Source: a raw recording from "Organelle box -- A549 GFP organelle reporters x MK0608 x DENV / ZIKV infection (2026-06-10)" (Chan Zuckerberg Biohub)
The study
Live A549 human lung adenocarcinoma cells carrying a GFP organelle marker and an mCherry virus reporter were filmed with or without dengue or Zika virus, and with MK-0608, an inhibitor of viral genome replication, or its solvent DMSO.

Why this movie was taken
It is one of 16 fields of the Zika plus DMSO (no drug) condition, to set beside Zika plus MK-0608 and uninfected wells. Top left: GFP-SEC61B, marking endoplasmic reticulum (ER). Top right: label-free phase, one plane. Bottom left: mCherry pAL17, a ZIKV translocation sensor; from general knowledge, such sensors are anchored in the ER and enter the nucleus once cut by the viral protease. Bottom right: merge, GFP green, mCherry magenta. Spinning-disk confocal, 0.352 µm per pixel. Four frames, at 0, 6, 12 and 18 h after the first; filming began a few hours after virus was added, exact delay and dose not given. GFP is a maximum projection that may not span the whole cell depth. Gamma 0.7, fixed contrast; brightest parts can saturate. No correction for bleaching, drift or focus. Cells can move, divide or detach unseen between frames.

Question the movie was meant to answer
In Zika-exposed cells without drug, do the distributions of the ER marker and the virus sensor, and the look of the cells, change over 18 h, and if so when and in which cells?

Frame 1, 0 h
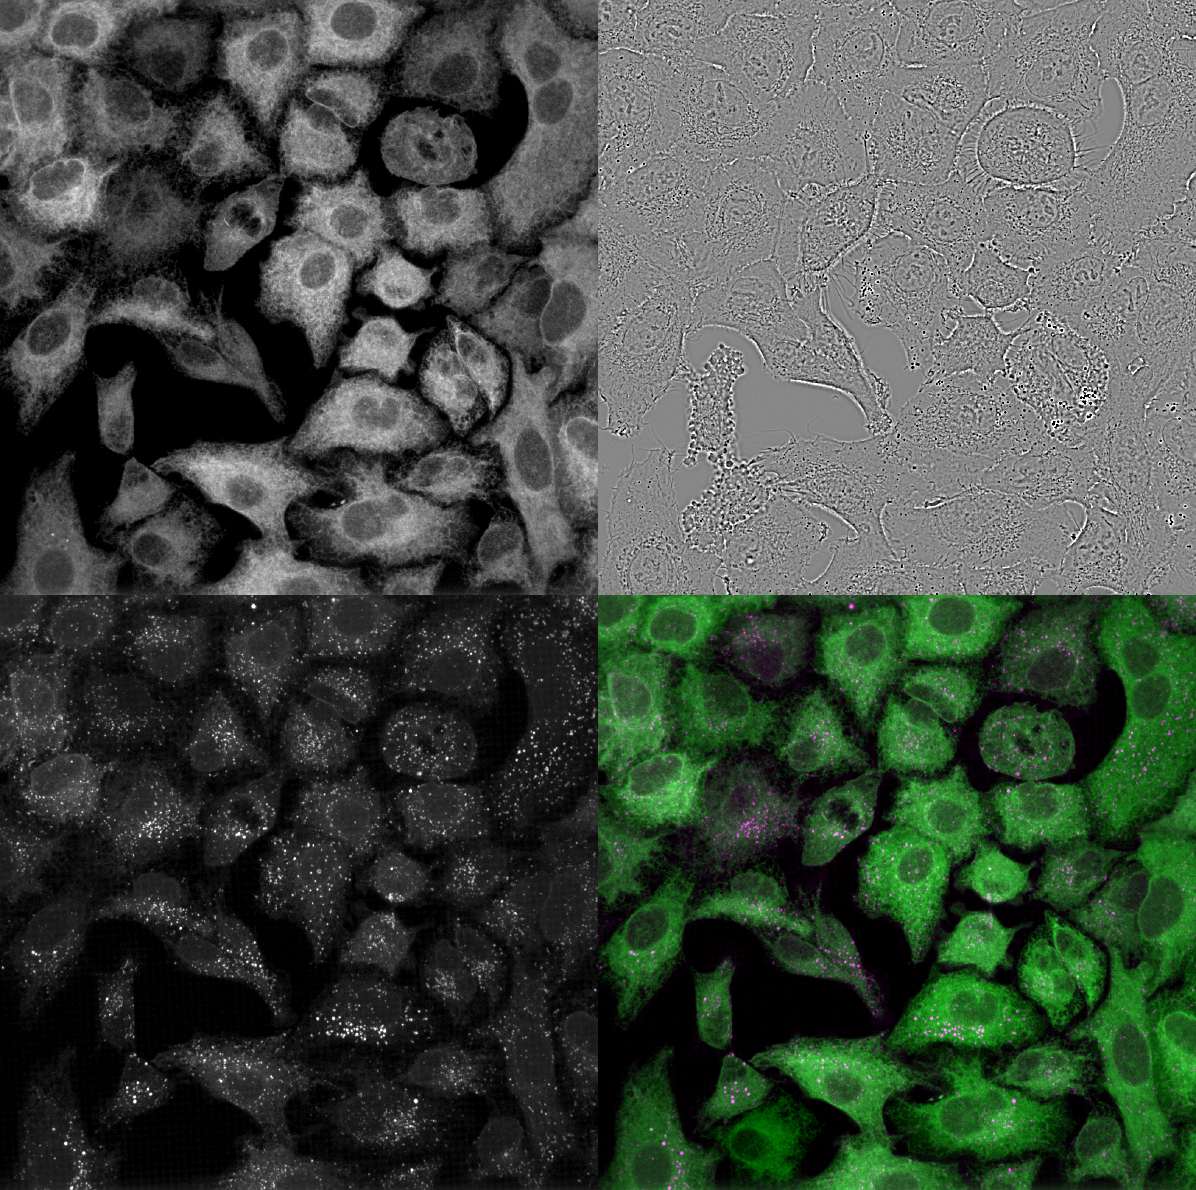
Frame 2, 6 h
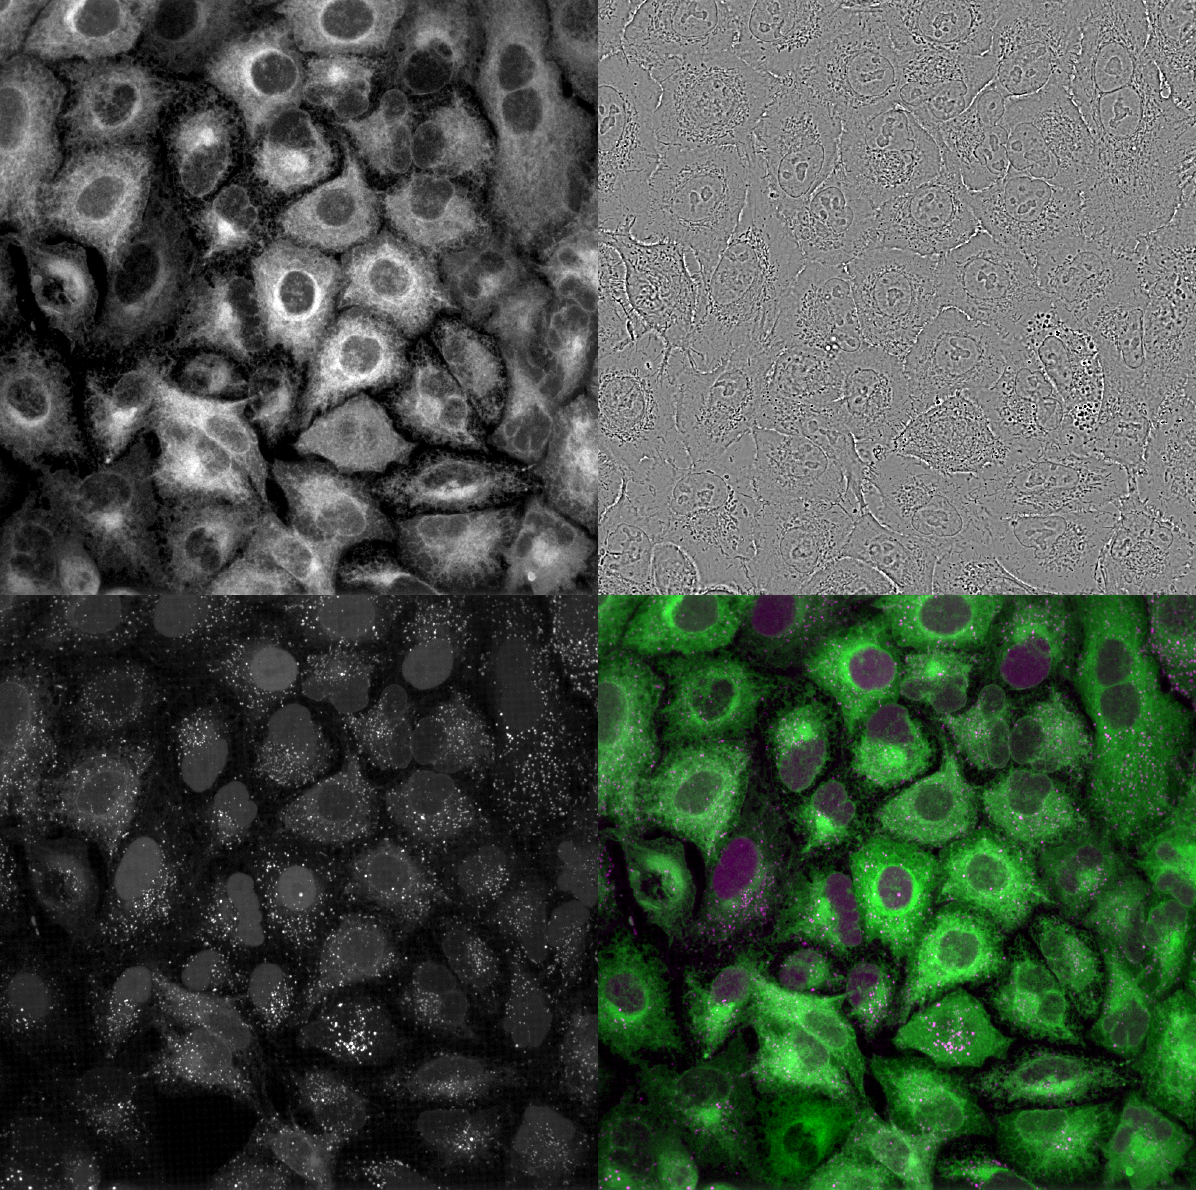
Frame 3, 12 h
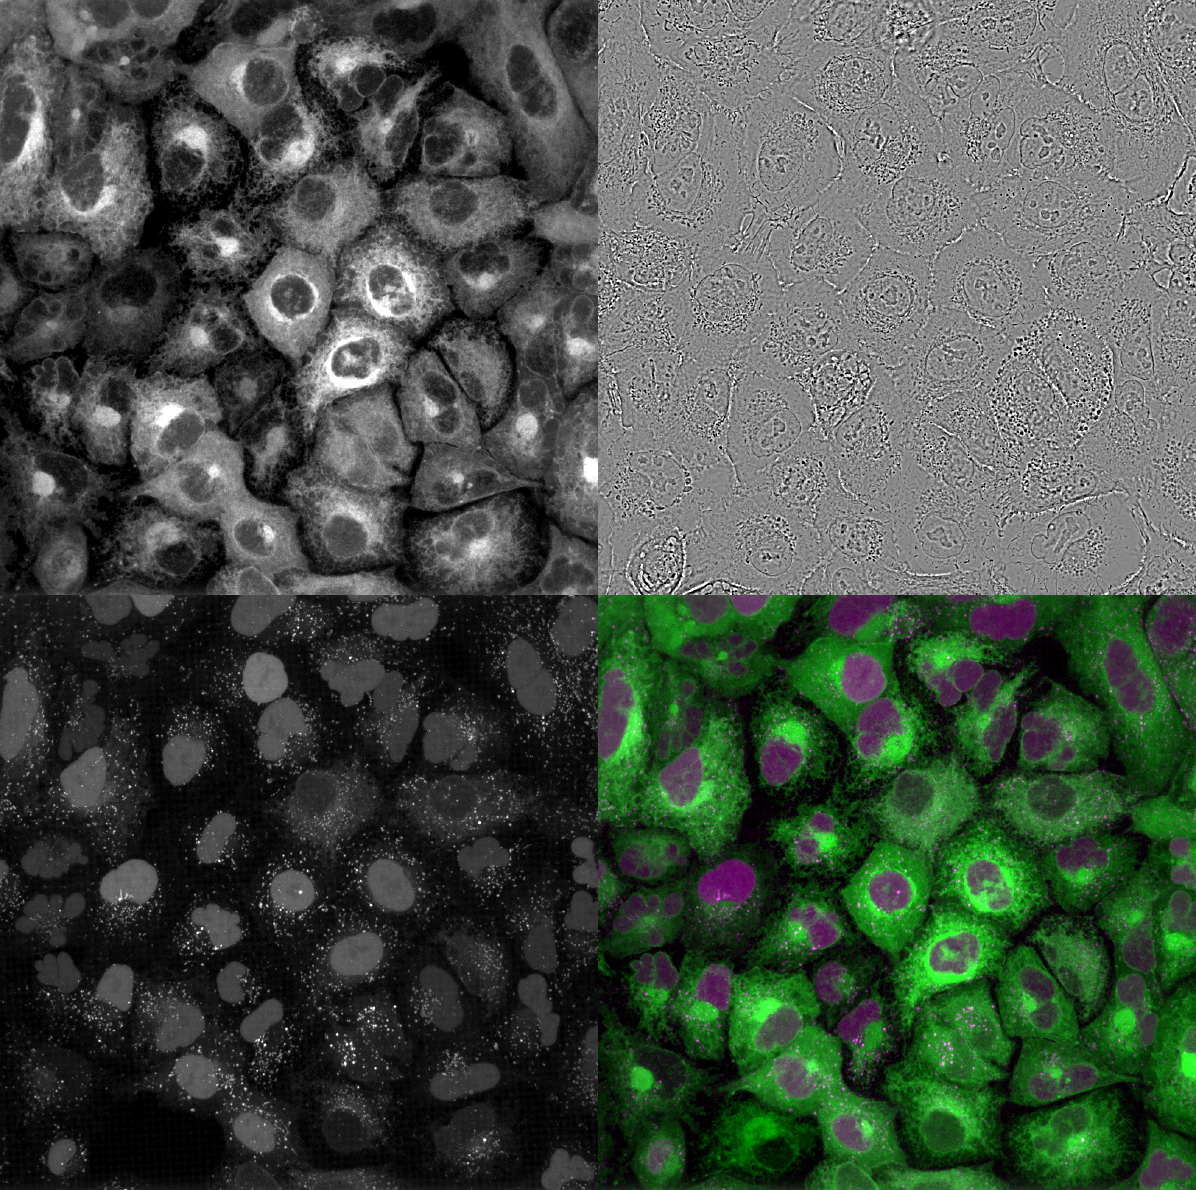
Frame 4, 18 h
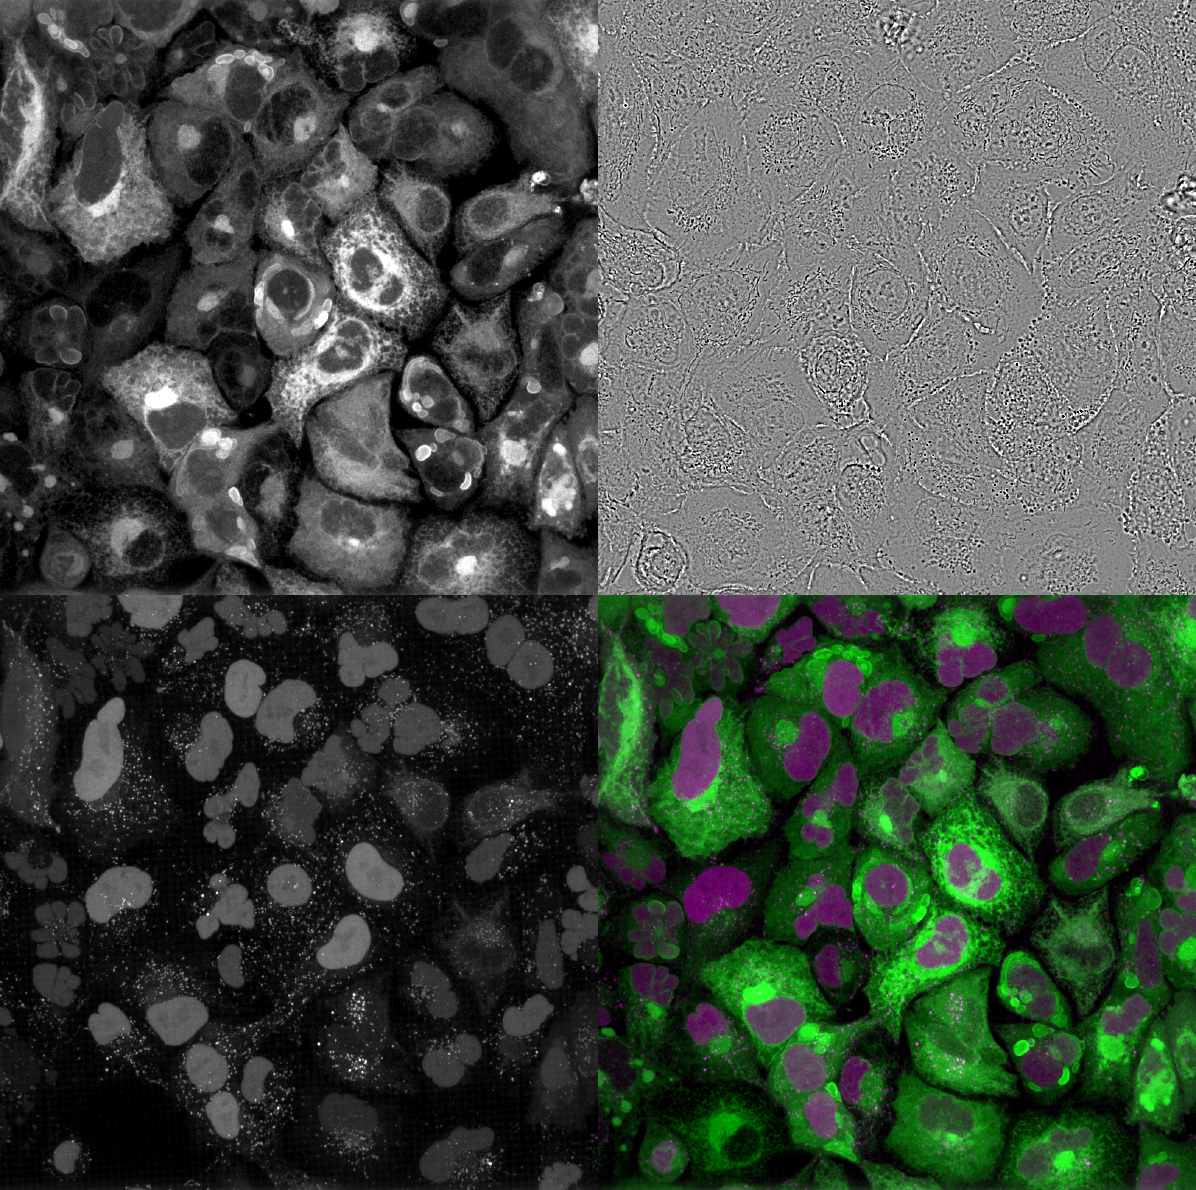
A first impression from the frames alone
Late SEC61B bodies are discrete, often bright-rimmed, and lack visible sensor. Seen: smooth oval or crescent bodies stand apart from the compact juxtanuclear mass; several have a bright rim and dimmer core, and some lie at the cell margin. In the merge they carry SEC61B without obvious mCherry. Known: overexpressed ER membrane proteins with GFP can produce stacked or whorled organised smooth ER, and flaviviruses produce convoluted membranes. Inference: the bodies may be closed sheets or whorls, or dilated ER, formed after the sensor was cut or from a domain that excludes it. Their position away from the nucleus makes them unlikely to be only the usual perinuclear factory.

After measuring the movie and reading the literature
Zika cells form closed, ER-marked oval bodies late
Late in Zika infection without drug, some lung cancer cells in all 3 fields examined (all from one well) gather the ER marker into smooth oval bodies about 4 micrometres across, while almost none were found in one drug-treated infected field and two uninfected fields.

Missing tests first: no z-stack, electron microscopy, DNA stain, second ER marker, PERK test or second infected well is available, so what the bodies are, and what causes them, is untested.

Seen: at 18 h, some Zika-exposed undrugged A549 cells contain smooth SEC61B ovals, crescents and slabs apart from the juxtanuclear mass, in 3 of 3 fields of one well. In 28 hand-picked bodies from two fields the median diameter was 3.9 µm, and all 28 had cores brighter than their surroundings (median 3.3 times); 22 had a rim over 1.1 times the core and 6 did not. Picking favoured rimmed bodies, and the rim estimate is biased upward. A few crops show matching outlines in phase; most do not resolve them.

Rimmed objects numbered 1, 0, 6 and 25 over the four times in the three infected fields, against 1, 0 and 0 at 18 h in one drug-treated infected and two uninfected fields. All compact bright objects rose to 48, 57 and 31 against 5, 0 and 2, but these include juxtanuclear masses, and 111 of the 136 were not rimmed. Bodies are present by 12 h in one field. Against a clean link, one uninfected cell has a bright ring and small spots. In the drug field many nuclei hold sensor without bodies, which may be drug effect or delay.

The sensor argument fails. mCherry is as faint inside the bodies as outside (0.016 against 0.015, slightly more inside, p=0.03). Nothing shows an excluding domain. Intact nuclear lobes, which carry mCherry and are dark in GFP, are unlike the bodies.

Display and projection: the maximum projection cannot easily explain discrete bodies seen in infected but not control fields processed alike, but it can add top and bottom membrane and so fill a hollow core. Saturation flattened at least one body. The rim-to-core ratio of 1.26 lies between simulated hollow shells (at least 1.44) and solid bodies (1.00), with assumed optics. Four frames hide how bodies form.

Inferred: stress whorls carry GFP-Sec61B and need PERK (PMC8026990), and Zika activates PERK in A549. The strongest rival is the ER vacuolation already reported for Zika (PMC6971992). GFP stacking alone is unlikely but may contribute. Only the live appearance of these filled ovals in Zika-exposed A549 cells is left as possibly new; I score it a new case of a known kind.

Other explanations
1) Zika paraptosis-like ER-derived vacuoles (swollen ER). For: same virus, ER origin, rims, phase outlines. Against: cores about 3 times the surround, though a maximum projection adds top and bottom membrane and could fill a hollow core. About 0.33, the strongest rival.
2) GFP-driven stacking (OSER). For: known for GFP-tagged ER proteins (background); one uninfected cell with bright spots. Against: otherwise absent in two uninfected fields with the same marker; Sec61B overexpression did not increase stress whorls. Sole cause 0.07; contributor about 0.3.
3) Nuclear lobes or micronuclei. For: infected nuclei are strongly lobed and lobes have SEC61B rims. Against: lobes hold mCherry and are dark in GFP, bodies the reverse. Ruptured micronuclei filled with ER are not excluded without a DNA stain. About 0.08.
4) Engulfed debris, dying fragments or lysosomal GFP. For: some bright granular edge cells look unhealthy. Against: many bodies lie in flat attached cells. Untested by any lysosome marker. About 0.08.
5) Ordinary perinuclear replication compartment. Against: position and sharp outlines; the juxtanuclear masses in the same cells fit better. About 0.05.
6) Density, age or light damage: bodies are absent in dense uninfected fields of the same filming age, one field per condition. About 0.04.

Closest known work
Nearest opened: PMC8026990: ER stress forms Sec61-containing whorls, labelled by GFP-Sec61B, needing PERK; without PERK the ER swells into large spheres. Same: marker, compact ER bodies. Differs: thapsigargin and other stressors, NRK and other cells, electron microscopy shown; no Zika in the passages read.
Nearest for the virus: PMC6971992 (review, opened), citing Monel 2017: Zika makes extensive ER-derived vacuoles and paraptosis-like death. Same: virus, ER-derived bodies. Differs: vacuoles, not SEC61B-filled ovals; Monel 2017 itself was not read.
PMC10754076 (passages): live Zika in HeLa, ER clusters merge into perinuclear compartments as the network thins; no rimmed ovals in the passages read.
PMC13288479 (passages): Zika in A549 gathers modified ER at an aggresome beside the nucleus; fits the juxtanuclear mass.
PMC8265652 (passages): sustained PERK activation by Zika in A549.
PMC9640912 (passages): live ER reporter in dengue; nothing similar in the passages read.
PMC7708840 (abstract only): Zika-induced tubular matrices in central ER.
Left as new: only the live appearance, 12 to 18 h into filming, of discrete SEC61B-filled ovals apart from the juxtanuclear mass in Zika-exposed A549 cells; they may be the known vacuoles or whorls.

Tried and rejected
The first detector failed to run. The second merges juxtanuclear masses with bodies and misses part of the bodies, so it gives a trend, not a body count; 111 of its 136 infected-field objects at 18 h are not rimmed. FFT registration hit its search limit in every movie and was discarded; a mask-shift test aligned GFP and mCherry within 1 pixel in main and C4_14 and failed in C4_6. The nuclear rim/core reference varied: 1.85, 1.67 and, in C4_6 where the shift test failed, 1.26, equal to the bodies, so rim/core alone does not tell them apart; the bright core does. Sensor exclusion was tested and dropped: slightly more mCherry inside (p=0.03), and likewise in non-rimmed objects (0.030 against 0.023, p=0.002). Hollow against filled stays open. Loss of the ER network was judged by eye and not measured. Monel 2017 did not come up.

